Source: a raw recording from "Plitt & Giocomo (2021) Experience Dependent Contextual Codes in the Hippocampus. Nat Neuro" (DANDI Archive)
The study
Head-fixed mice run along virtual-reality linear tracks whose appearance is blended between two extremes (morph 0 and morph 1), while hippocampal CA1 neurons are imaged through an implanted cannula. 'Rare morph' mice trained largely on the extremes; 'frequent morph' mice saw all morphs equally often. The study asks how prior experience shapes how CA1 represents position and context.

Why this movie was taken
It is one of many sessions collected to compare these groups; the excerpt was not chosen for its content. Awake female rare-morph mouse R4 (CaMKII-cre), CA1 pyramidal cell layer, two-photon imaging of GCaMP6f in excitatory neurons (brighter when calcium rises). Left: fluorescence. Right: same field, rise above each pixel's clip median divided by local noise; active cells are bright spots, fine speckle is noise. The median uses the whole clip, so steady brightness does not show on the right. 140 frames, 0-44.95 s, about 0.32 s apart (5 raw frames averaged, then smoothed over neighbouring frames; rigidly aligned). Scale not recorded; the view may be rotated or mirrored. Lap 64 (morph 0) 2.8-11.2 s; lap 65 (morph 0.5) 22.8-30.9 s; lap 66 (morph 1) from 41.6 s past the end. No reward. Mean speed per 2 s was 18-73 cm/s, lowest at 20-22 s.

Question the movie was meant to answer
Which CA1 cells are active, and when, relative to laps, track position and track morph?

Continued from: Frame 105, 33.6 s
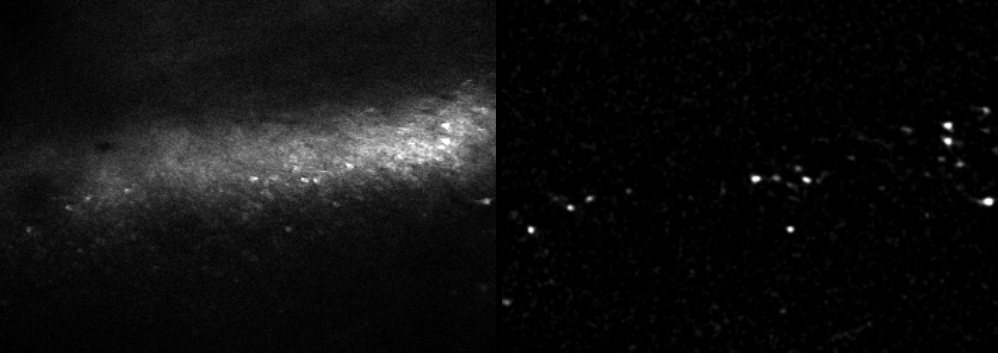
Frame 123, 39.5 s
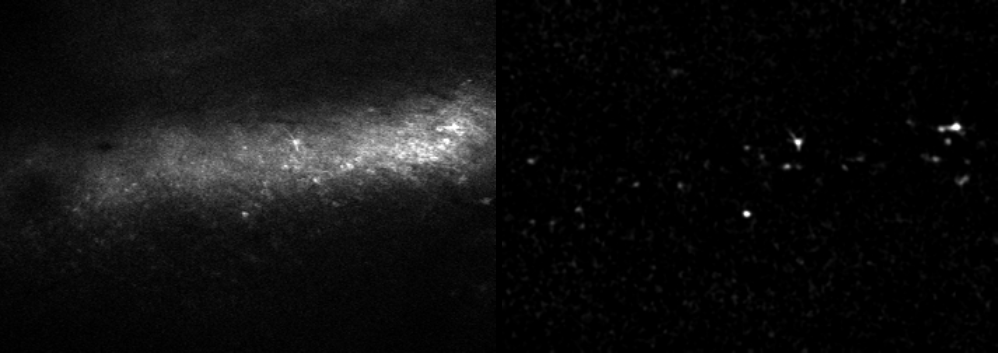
CA1 moves its activity from a broad mid-gap set to a few cells, with no track running. The cell cut off by the field's edge completes its slow decay, its process gone by 34.6 s and its soma near baseline by 36.5 s. Of the two bright-end somata, one is faint by 34.6 s but fires again from 37.2 s, while the other stays bright to 37.5 s and then declines; any shared input I proposed may have set their onset, but not their duration.

Mid-layer and dim-end cells remain numerous to 35.6 s, then most fall quiet by 37.5 s. That thinning resembles the first gap's, but comes somewhat sooner after lap end. Meanwhile, a diffuse structure and a curved process outside the layer flare near 37.2-37.5 s, probably dendrites or out-of-focus cells.

A mid-layer neuron with radiating processes appears by 37.8 s and is strongest near 39.1 s, its processes peaking no later than its soma, as bursts load its dendrites. By 39.5 s the soma beyond the layer joins it. This is the cell that fired before lap 64 and again in the first gap, and it was silent throughout laps 64 and 65, so it now looks selective for the time between tracks. A bright-end soma and a mid-layer soma that fired at about 20.0-20.4 s are active again too, so part of the late-gap population also recurs.

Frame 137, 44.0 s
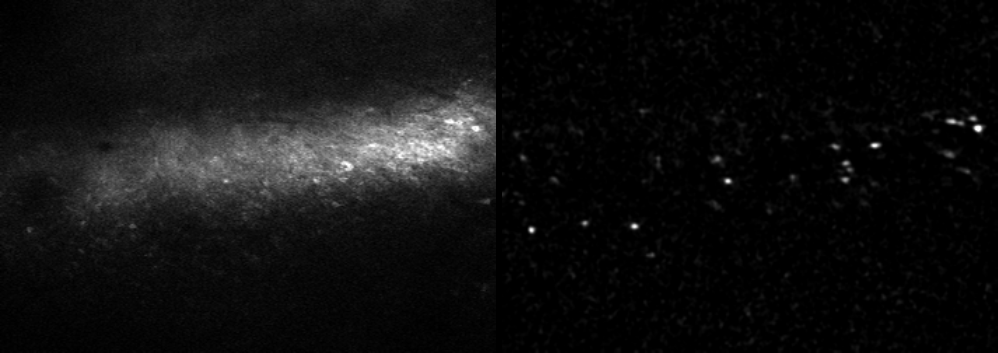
CA1 clears its between-lap set before lap 66 begins (41.6 s), then replays much of lap 65's opening sequence on the morph 1 track. The mid-layer neuron's processes lose their signal by 40.1 s and its soma is dark by 41.1 s, while the bright-end burster also fades, so both stopped spiking before the track appeared. The gap-selective soma beyond the layer weakens at 40.1 s but brightens again at 41.1 s, which suggests a second burst, and then falls silent on the track as before.

At 41.7 s activity is weak and scattered. Mid-layer cells strengthen by 42.4 s, others replace them by 43.3 s, and by 44.0 s a bright-end soma and one nearer mid-layer are intense, with several dim-end cells lit beyond the layer. Many, including the intense bright-end soma, fired at similar track positions in lap 65: from about 0.6 s after onset, population activity at matched times in the two laps correlates at about 0.5. The match with lap 64 is at most about 0.2 and soon vanishes.

The weak start resembles lap 64 in amount, but the cells are lap 65's. Return at matched positions is the repeat expected of place cells. It suggests that the morph 0.5 and morph 1 tracks share a map that morph 0 does not, although there is one lap per morph and early running was slower in lap 64.

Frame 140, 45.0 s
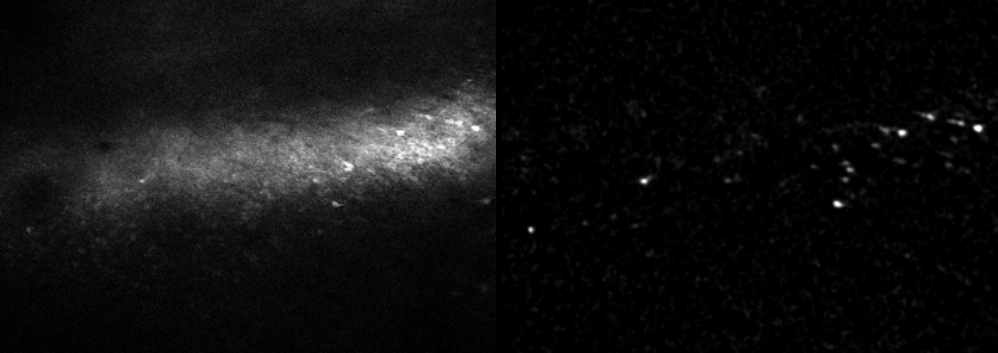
CA1 hands over again about 3 s into lap 66, on the morph 1 track, as some early-lap cells stop and at least three others ignite almost together. A soma near the layer's upper edge, one at the lower edge and a dim-end soma are each weak at 44.3 s and intense by 44.6 s. The dim-end cell's short process is already visible at 44.3 s, so a burst is probably loading a dendrite. A long, thin process beside the upper-edge cell brightens too, but may belong to another neuron. Of the three, the lower-edge soma is the cell that flared at a similar track position in lap 65, whereas the other two were quiet there, so the repeat is only partial.

Meanwhile two of three cells beyond the layer and two mid-layer somata fade by 44.6 s, while the bright-end soma stays intense, implying continued firing. That soma was also active here in lap 65.

The clip ends mid-lap. Of 29 cells active so far in lap 66, 17 also fired early in lap 65, against about five expected by chance, and they peaked in a similar order; only three were shared with early lap 64. This favours place coding that groups morph 0.5 with morph 1. In other work, CA1 maps also switch abruptly near the middle of a morph series between two familiar enclosures (PMC9065029), but a single lap of each cannot exclude lap-to-lap variability.

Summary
CA1 pyramidal cells take spatial and sensory input from CA3 and entorhinal cortex, while inhibition keeps most silent. A cell that bursts admits calcium, which GCaMP6f reports with a lag. Throughout this movie, a small, changing set of cells was active while the mouse ran. Lap 64 (2.8-11.2 s, morph 0) began quietly, recruited cells by 3.6 s, thinned by 4.9 s and then passed activity through staggered groups. Firing continued after the track ended: many bright-end cells joined by 12.6 s, then fewer, stronger bursters dominated by 14.6 s. Activity fell low near 21.3 s, around the slowest running, but rebounded before lap 65 (22.8-30.9 s, morph 0.5). That lap used largely different cells from lap 64, narrowed by 27.8 s and recruited many near its end. The second gap again went from many weak cells (31.7 s) to fewer strong ones (33.6 s), mostly not the first gap's. Lap 66 (from 41.6 s, morph 1) began weakly, then reactivated many of lap 65's early cells in a similar order. Processes often dimmed before somata, probably because thin dendrites clear calcium faster.

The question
The movie answers this in part. Cells fire in staggered transients during laps, and about as strongly between them (12.6-20.0 and 31.7-39.5 s), so sequence-like firing alone does not show position coding. Matching the same cells across laps is more telling. Of 29 cells active in lap 66 by 45.0 s, 17 were also active early in lap 65 (about five expected by chance), and activity at matched track positions correlates at about 0.46 between these laps. No stretch of the clip outside lap 65's start matches as well. Lap 64 correlates at only about 0.02-0.05 with either, and shares about as few early cells with them as chance predicts. This supports place coding that groups morph 0.5 with morph 1 and separates morph 0. It remains provisional: each morph appears once, lap 66 is incomplete, and early running was slower in lap 64. In one other recording from this mouse, laps at morph 0.5-0.75 also repeated one sequence; in another, laps at 0.75, 0.25 and 0 did not match, not even 0.25 with 0. Many laps per morph are needed.

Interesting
1. Laps 65 and 66 shared an opening sequence that lap 64 lacked (23.4-26.5 and 42.2-45.0 s). The intermediate track may have been treated as the morph 1 context; in other work CA1 maps switch abruptly near the middle of a morph series (PMC9065029). Lap-to-lap instability is the alternative. Confidence is high that the cells recur, low to moderate for the cause. Test: compare many interleaved laps at each morph, matched for speed.

2. One soma beyond the layer fired in all three between-lap periods (0-2.6, 13.3-19.7 and 39.1-41.4 s) and stayed dark during the laps, apart from signal decaying just after lap onset. More cells than shuffled timing predicts fired in at least two gaps and no lap (20 against about 11). CA1 may represent the gap as a context of its own, or these cells may follow time or distance since the track. Confidence is high for this cell's pattern, low for the cause. Test: vary gap length and visual content.

3. Bright-end cells reached their greatest numbers within a few seconds of both lap ends, before activity condensed (12.0-14.6 and 31.0-33.6 s), yet few were the same cells. A post-lap rise in excitability could recruit a changing set. Confidence is moderate for the pattern, low for the cause. Test: align tracked cells to lap end over many laps. Close neighbours often fired in succession too (13.6, 17.5 and 27.8 s), but no more often than shuffled cell positions predict.

4. The cell cut off by the field's edge climbed from 29.4 s, peaked at 30.7-31.0 s and decayed smoothly with a time constant near 2 s, reaching near baseline by 36.5 s. One strong burst with a large calcium load fits this better than firing throughout. A plateau could form a new field (PMC12483510), but this was not seen. Confidence is moderate for one dominant burst, low for plasticity. Test: check its firing on later laps and record dendritic voltage.

